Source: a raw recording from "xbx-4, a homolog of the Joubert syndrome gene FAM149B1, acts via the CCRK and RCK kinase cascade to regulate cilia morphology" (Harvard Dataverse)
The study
The authors study XBX-4, the worm homolog of the Joubert syndrome protein FAM149B1, in sensory cilia. The deposit holds movies of GFP-tagged XBX-4 in amphid, phasmid and AWA cilia, in wild type and dyf-18 mutants, with kymographs and particle velocities. DYF-18 is the worm CCRK kinase.

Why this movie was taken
It is one of many recordings made to look for and measure XBX-4 particle movement. All deposited recordings are included, also those filed as not moving or discarded, so movement should not be assumed. It shows the tail of a live dyf-18 mutant, imaged at the phasmid cilia. Grey is XBX-4::GFP, expressed from the xbx-4 promoter (promoter and tag order inferred from the file name). Dendrites and tissue autofluorescence may also appear; nothing is labelled. Single plane, one channel (488 nm), 228 frames 0.301 s apart, 0 to 68.3 s, 0.133 µm per pixel (field about 68 µm). No stimulus is recorded; age, immobilisation and orientation are unknown. Lightly smoothed, fixed contrast, gamma 0.5, no bleach correction; the brightest spots may clip. Probably motion-aligned by the authors: shifting black edges and whole-image jumps or rotations can be artefacts. Focus changes cannot be separated from intensity changes in a single plane.

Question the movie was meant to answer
Where is XBX-4::GFP in the phasmid cilia of a dyf-18 mutant, and does any of it move along them, in which direction and how fast?

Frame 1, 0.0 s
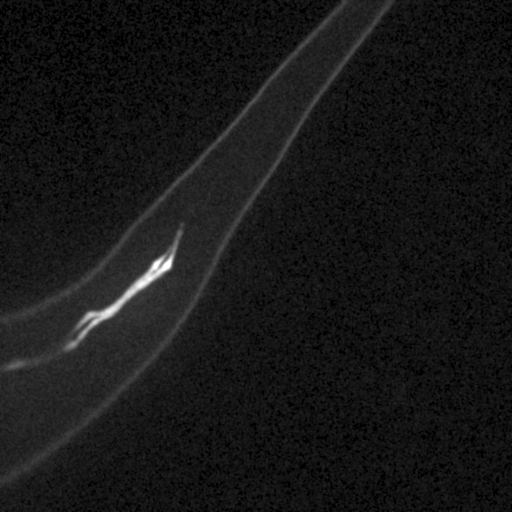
The phasmids are paired chemosensory organs in the worm's tail. On each side, PHA and PHB neurons send dendrites backward, each ending in a cilium. In wild type the cilium is roughly 8 µm long, and a periciliary compartment about 1 µm long joins it to the dendrite [PMC11043347]. Kinesin-2 motors normally carry IFT trains to the tip and dynein-2 returns them, at around 0.5 to over 1 µm/s. From other work, DYF-18/CCRK acts through the MAK-family kinase DYF-5 to restrain cilium length [PMC9391949]. The movie asks where XBX-4::GFP sits without DYF-18, and whether any of it rides transport.

The neurons already hold abundant XBX-4::GFP. The tail narrows toward its tip, so the faint process entering from the wider body is probably dendrite. Two strands continue from it, running closely together for about 17 µm and ending in two bright swellings. Beyond these, thinner, dimmer processes converge and extend just under 6 µm toward the tail tip. I read the swellings as the periciliary endings of the PHA and PHB dendrites and the thin processes as their cilia, which puts most protein in dendrites and bases. Wild-type tails with the same reporter support this: one has a similarly long bright dendrite, a bright swelling, then a thinner cilium. The bright strands could in principle be abnormal, elongated cilia, but that is unlikely; no base marker is present to settle it. The faint body outline is probably autofluorescence. One frame cannot show movement.

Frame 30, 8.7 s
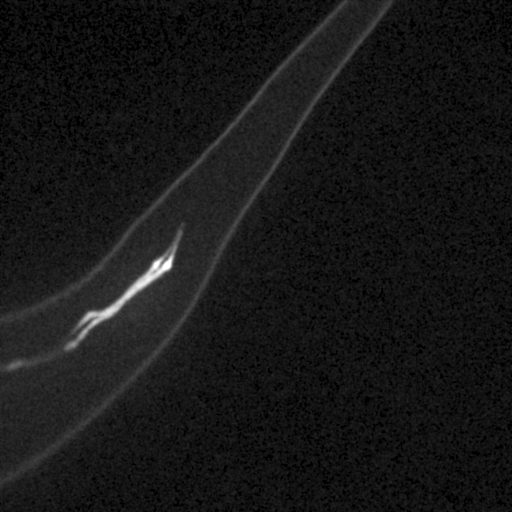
The phasmid neurons kept XBX-4::GFP in the same places for almost 9 s. Both bright swellings, the paired strands and the dimmer cilia beyond them keep their shape, length and brightness.

Stability is still informative. The spot on the faint dendrite stays put, although a vesicle carried steadily at about 1 µm/s would have moved some 9 µm. It is therefore probably a local pool, or a stretch of process lying in focus, rather than cargo in transit.

In the cilia, no bright mass of protein has left the swellings or piled up at the tips. Nor does a train cross them between these moments: followed continuously, the cilia show only flicker, with no slanting track outward or back. A train carrying about a fifth of the local signal would have stood out, so any IFT carrying XBX-4 here is fainter than that, or too evenly loaded to show separate particles.

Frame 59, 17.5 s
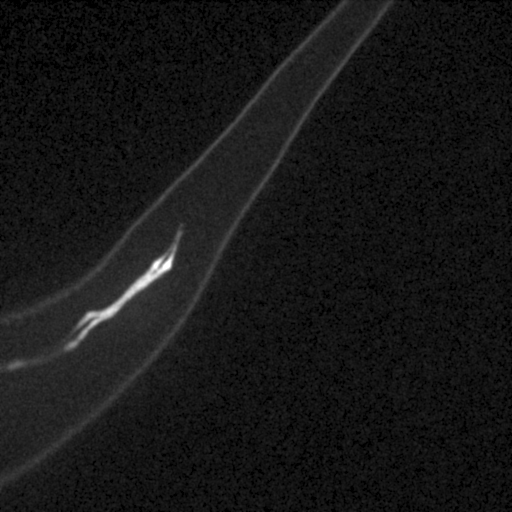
XBX-4::GFP remains in a steady distribution in these dyf-18 phasmid neurons, with no directed movement resolved by 17.5 s. The paired strands, both swellings and the cilia keep their lengths and arrangement, and the spot on the dendrite still has not travelled. The middle of the strands is about a tenth dimmer, which bleaching or a small focus drift could explain, so this is not evidence that protein left them.

A train moving at 0.5-1 µm/s would need about 6-12 s to cross the cilia, long enough to appear at many successive moments, yet no particle advances or returns there. In a wild-type tail with the same reporter, XBX-4 visibly streams outward along the cilium at about 0.8 µm/s. Trains of that kind are therefore not seen here, although fainter ones remain possible. The stationary spot probably reflects local retention, whereas the smoother strands could hold either anchored protein or a freely exchanging pool at steady state.

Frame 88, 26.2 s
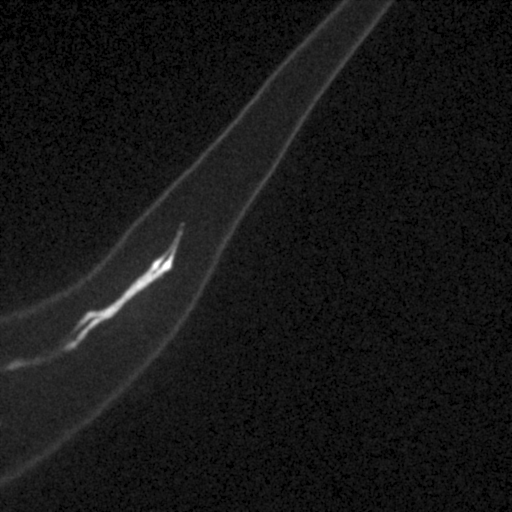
The dyf-18 phasmid neurons still hold XBX-4::GFP in one steady pattern, and no particle is seen leaving the swellings or advancing along the cilia by 26.2 s. A small bead at the extreme ciliary tip has stood there since the start, beyond a slightly dimmer gap. Its brightness only flickers, so I would not call it fresh delivery; it is probably a small standing pool where the longer of the two cilia ends.

The pool's boundaries persist too. Signal drops sharply from each swelling into its cilium, as expected where a wide periciliary ending meets a much narrower axoneme, though a diffusion barrier or local binding could add to it. The other step, where the faint dendrite meets the bright strands, is less telling, because in a single plane the dendrite may simply run out of focus there.

The spot on the dendrite also stays put, supporting a retained pool. Small trains inside the bright strands could still go undetected.

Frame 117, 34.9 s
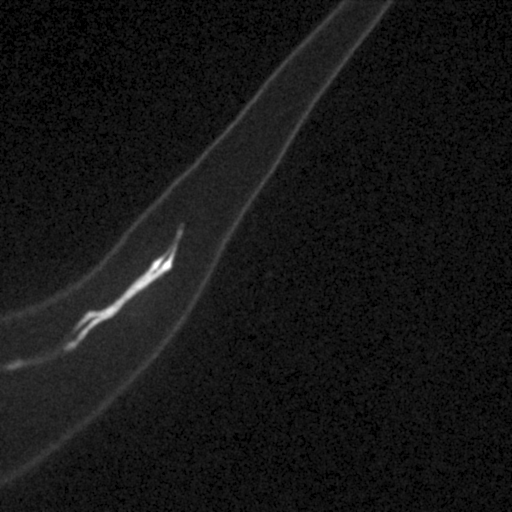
The dyf-18 phasmid neurons again keep XBX-4::GFP in the same compartments, with no directed transport resolved by 34.9 s. Both swellings stay brightest, the cilia keep their reach toward the tail tip, and the spot on the dendrite stays where it was. The beading near the ciliary tip is a standing feature: a brighter patch and, about 1 µm beyond it, the terminal bead have kept their places since the start, and nothing leads up to them along the cilium. They are probably small XBX-4 pools where the two cilia end at slightly different levels, not arriving cargo. In other work, loss of the related kinase ICK makes IFT proteins pile up at ciliary tips [PMC8500422], but these beads are weak and their cause is not shown.

Half the recording has now passed without net gain at the tips or clear loss from the swellings. That fits a mostly retained XBX-4 pool, or exchange that is balanced. Trains that are sparse or dim against this pool remain possible, and stillness in a mutant cannot by itself be attributed to losing DYF-18.

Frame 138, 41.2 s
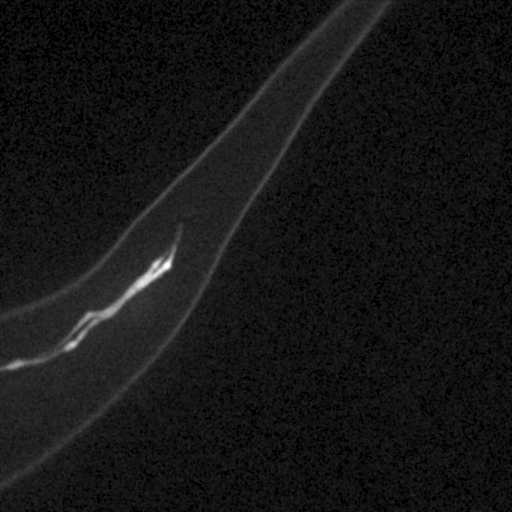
The tail probably tilted slightly or changed depth, bringing more of the phasmid dendrites into the focal plane, rather than the neurons moving XBX-4::GFP. Beginning just after 39 s and still under way at 41.2 s, roughly 9 µm of dendrite brightens together, the dendritic spot nearly threefold, while the cilia and the upper swelling dim. Transport near 1 µm/s would need several seconds and should show an advancing particle; none is seen, and the dendritic spot stays essentially in place.

The shift exposes useful anatomy: the second strand can now be followed back beside its partner into the faint process, which looks continuous with both. The sharp start of the bright strands was therefore partly a focus effect rather than a compartment border. This favours reading the strands as PHA and PHB dendrites, with swellings at the ciliary bases. The tip dimming should not be read as export.

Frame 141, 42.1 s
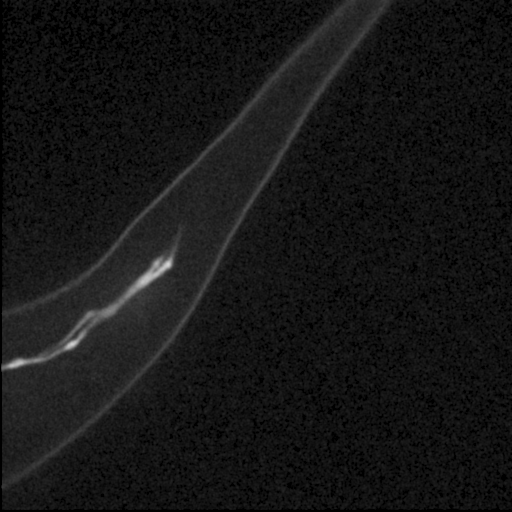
The tail probably continued the same tilt or depth change, so the phasmid neurons are being viewed at a different level rather than sending XBX-4 back from their cilia. Over 0.9 s the dendrite and its spot brighten, while the middle of the strands, both distal swellings and the cilia dim. Cargo at about 1 µm/s would cover less than 1 µm in that time, yet the changes span more than 20 µm. No particle advances, and the neurons hardly move sideways, as expected if the change is in depth.

The bright thickening at the proximal end of one strand stays distinct and in place as the strands beyond it dim, so it probably marks a local XBX-4 pool. A dendritic accumulation or varicosity is the likelier reading, because the neuron continues past it to a brighter swelling from which the thin cilium arises. A misplaced ciliary base, with the strand beyond as an elongated cilium, is less likely but not excluded.

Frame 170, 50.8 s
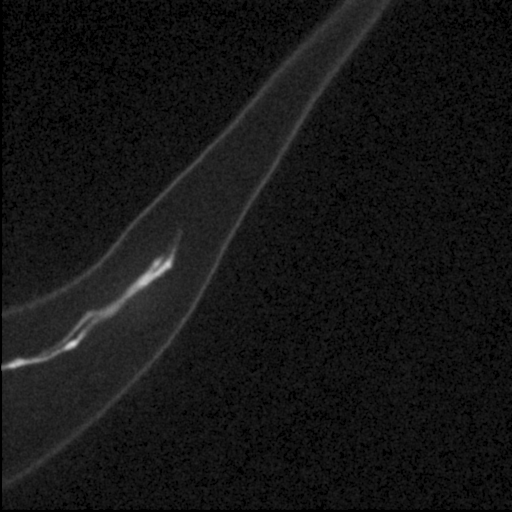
The phasmid neurons settle into the new view, and their XBX-4::GFP again holds a steady pattern, with no directed movement resolved between 42.1 and 50.8 s. The distal dimming deepens for only about another 0.3 s, then neither continues nor recovers. That fits a completed change in tail posture or depth better than continuing export from the cilia. The cilia stay blurred, at roughly a quarter of their earlier signal, and their tips are hard to see, so this view tests ciliary transport less well than the first 39 s did.

The better-focused dendrite offers a new test. About 8 µm separates its bright spot from the thickening at the start of the strand, a distance cargo moving at 1 µm/s would cover within this interval. Both pools stay in place, and no distinct particle passes between them. They are therefore probably retained protein rather than moving carriers, although faint or brief traffic could be missed.

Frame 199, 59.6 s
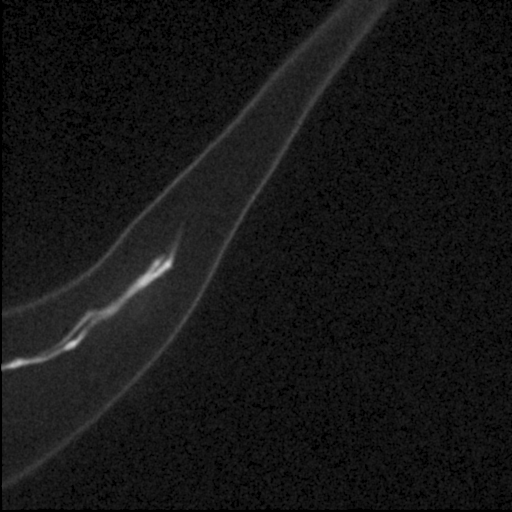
The dyf-18 phasmid neurons keep the same XBX-4::GFP pattern, with no directed movement resolved between 50.8 and 59.6 s. The spot on the dendrite and the thickening at the start of the strand stay in place, and no distinct particle travels between them or along the strands.

The cilia remain out of focus, and their dim signal and visible reach do not change beyond flicker, so there is no sign of growth, shortening or delivery to the tip. The upper swelling is likewise no brighter or dimmer than before.

The lasting new pattern further weakens export as the reason for the dimming around 39-42 s: neither cilia nor swellings go on losing signal, and the dendrite goes on gaining none. Faint or balanced traffic in the blurred cilia remains possible.

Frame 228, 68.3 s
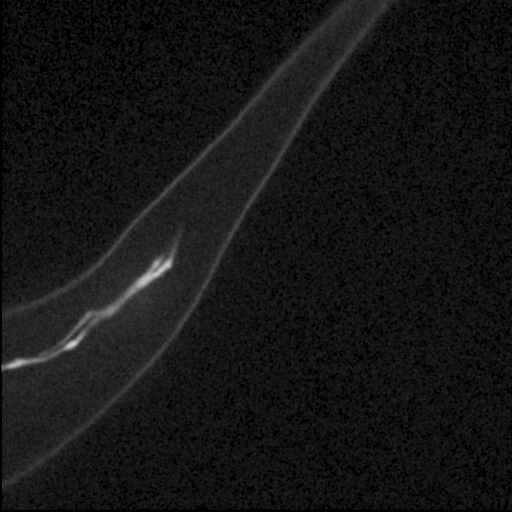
The dyf-18 phasmid neurons end the recording with XBX-4::GFP in the same pools, and I resolve no directed movement between 59.6 and 68.3 s. The dendritic spot, the thickening at the start of the strand and the distal swellings all stay in place. The cilia stay dim and blurred, with no loss or gain of reach beyond flicker.

Over 68 s, most visible XBX-4 therefore behaves as a retained pool or one in balanced exchange, strongest in the dendritic strands and local swellings and weak in the cilia. Followed continuously, neither the dendrites nor the cilia show a moving particle in either direction, so no direction or speed can be assigned. The firmest test is the first 39 s, while the cilia were in focus. Wild-type tails with the same reporter do show XBX-4 streaming outward from the swellings, but so, more slowly, does another dyf-18 animal. The stillness here is therefore not an inevitable result of losing DYF-18.

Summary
PHA and PHB are tail chemosensory neurons whose dendrites end in cilia. IFT normally carries cargo outward on kinesin-2 and back on dynein-2. From other work, DYF-18 helps restrain cilium length [PMC9391949].

In this dyf-18 mutant, the neurons held XBX-4::GFP in one stable pattern from 0 to about 39 s. It was abundant in two paired strands about 17 µm long, probably dendrites, brightest in the swellings at their distal ends, probably the ciliary bases, and weak in the cilia extending just under 6 µm farther. A spot on the dendrite and small beads at the ciliary tips stayed in place. Between about 39 and 42.4 s, the dendrite brightened while distal regions dimmed, over more than 20 µm. That is too fast and too widespread for IFT, so the tail probably tilted or changed depth. The new pattern then persisted to 68.3 s, with the cilia dim and out of focus. Most visible protein therefore behaves as a retained pool, or as one in balanced exchange.

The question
Where: XBX-4::GFP is present along the phasmid cilia, but weakly; most sits in the swellings at their bases and in the dendrites (0 and 17.5 s). Wild-type tails with the same reporter share this layout, which makes the alternative, that the bright strands are elongated cilia, unlikely. Without a base marker it is not excluded.

Movement: none is seen, so there is no direction or speed to give. Followed continuously over the first 39 s, the cilia show no track outward or back, although a train carrying about a fifth of the local signal should have been visible. After 42 s they are a weaker test, and the change at 39-42 s should not be counted as transport. In a wild-type tail, XBX-4 streams outward from the swelling at about 0.8 µm/s and not along the dendrite. Another dyf-18 animal also shows outward movement, at roughly 0.3-0.5 µm/s. So losing DYF-18 does not always stop XBX-4, and a few animals cannot show whether it slows it.

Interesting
1. The neurons show a sharp fall in XBX-4 beyond the swellings, before and after the focus shift. A wide periciliary ending meeting a narrow cilium could explain it, and a ciliary gate could add to it. I am confident of the fall and unsure of its cause. Transition-zone and axonemal markers, plus a volume-filling fluorophore, would separate these.

2. The cilia carry two faint, stationary beads near their ends, about 1 µm apart, for as long as they are in focus. They probably mark where the two cilia end, with a little XBX-4 held at each tip. Confidence in the beads is moderate, and in their meaning low. An axonemal marker and FRAP would test this.

3. The dendritic spot stays put for 68 s, as does a thickening about 8 µm farther along one strand, so XBX-4 may be held at membrane or vesicle clusters, though locally thicker dendrite is possible. Confidence in their stability is high, and in retention moderate. FRAP would show whether the molecules exchange, and vesicle and basal-body markers could identify the sites.

